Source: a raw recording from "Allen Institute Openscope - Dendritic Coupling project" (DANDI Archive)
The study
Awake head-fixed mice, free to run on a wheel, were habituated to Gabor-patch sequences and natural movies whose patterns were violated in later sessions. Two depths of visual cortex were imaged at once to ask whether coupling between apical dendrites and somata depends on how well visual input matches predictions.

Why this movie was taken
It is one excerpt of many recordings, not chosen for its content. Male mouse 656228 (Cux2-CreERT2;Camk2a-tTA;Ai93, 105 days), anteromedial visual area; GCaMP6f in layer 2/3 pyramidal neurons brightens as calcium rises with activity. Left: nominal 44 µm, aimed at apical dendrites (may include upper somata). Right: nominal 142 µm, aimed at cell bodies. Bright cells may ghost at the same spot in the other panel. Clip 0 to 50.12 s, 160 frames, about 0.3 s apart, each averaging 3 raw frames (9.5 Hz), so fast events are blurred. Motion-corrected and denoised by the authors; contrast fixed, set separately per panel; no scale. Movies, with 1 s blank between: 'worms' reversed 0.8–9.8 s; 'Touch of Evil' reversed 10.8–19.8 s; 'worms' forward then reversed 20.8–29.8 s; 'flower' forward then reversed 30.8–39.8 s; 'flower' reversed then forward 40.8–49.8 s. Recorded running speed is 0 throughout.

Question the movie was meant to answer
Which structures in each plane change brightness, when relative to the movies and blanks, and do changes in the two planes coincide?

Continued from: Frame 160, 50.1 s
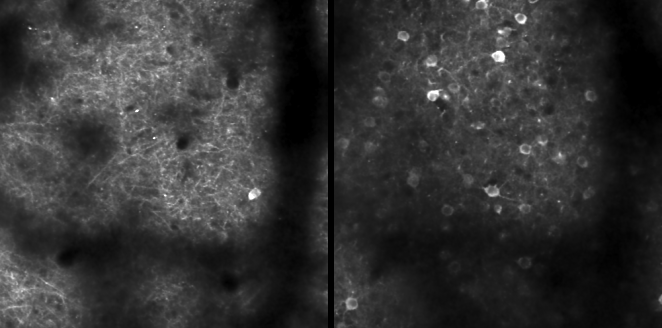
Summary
Layer 2/3 pyramidal neurons receive much feedforward and local input near the soma and much top-down input in their apical dendrites (PMC10192216). GCaMP6f reports the resulting calcium slowly. Here activity was sparse and staggered against a mostly steady background, but the same small sets returned. One upper deep soma fired at 0.9, 3.2, 10.4, 29.6–30.6, 32.5, 45.1 and 49.5–50.1 s. The small neighbour of the dendrite-bearing cell burst at 5.7–6.9 and 24.0 s. A soma in the vessel shadow and a diffuse deep soma fired together in at least four episodes. Shallow processes brightened in sets, usually clearing within about a second: at 3.2, 5.7, 9.8, 16.4, 18.3, 28.7, 29.6, 38.5 and 46.7–48.2 s. The most widespread shallow event, including a long unbranched process, came at 10.4–10.7 s in a blank. Calcium returned close to its starting pattern between events, as at 39.1 s. The mouse was stationary, so running did not drive these events; arousal and eye movements are unknown.

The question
The movie answers this partly. Structures that change include deep somata, a few deep processes, and shallow branches and puncta. Nothing locks reliably to transitions. The upper soma rose at the first onset but at no other. A wide shallow wave followed the first offset by about 0.6 s, but not the others. A margin cell rose near two offsets, at 19.9 and 39.4–39.7 s, the second slightly early. Most other events occur mid-movie. The planes coincide at 3.2, 5.7, 9.8–10.7, 16.4, 18.3, 29.6, 38.5 and 47.0–48.2 s. They diverge at 25–26, 45.4 and 49.5–50.1 s (somata with little or no shallow rise), while at 28.7 s the branches have only a deep punctum as partner. No shallow branch can be traced to a soma, and single trials at this frame rate cannot separate coupling from shared input or show prediction dependence.

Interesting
1. A shallow fork, a short segment and a dim deep soma beside the fork rise together at 3.2, 27.7 and 47.0 s, and weakly at 7.6 s, while the shallow spot over the soma stays nearly flat. This is the clip's best candidate for one neuron seen at both depths. Confidence is high that they co-vary, moderate that they are one cell. A depth stack or single-cell fill would decide.

2. A V-shaped branch, a curved segment and a short piece fire as a unit at 18.3, 28.7 and 38.5 s, 7.5–7.9 s into three different movies. In this animal's recording three days earlier they fired together again, but about 3 s into three movies, so neither a fixed scene nor a fixed delay explains them. One neuron, or a tight ensemble on a slow rhythm, is possible. Confidence is high for the grouping, low for its cause. Many trials with pupil tracking would test it.

3. The upper soma has different company each time: an elongated deep process and branches beyond the vessel at 9.8 and 29.6 s, both near the end of a 'worms' presentation, but none at 50.1 s. At 10.4–10.7 s it dims while the long process beside it still brightens, so that process is probably another cell's. A closing-scene response or chance could explain the repeat; confidence is low with two trials. Repeating 'worms' with the ending altered would test it.

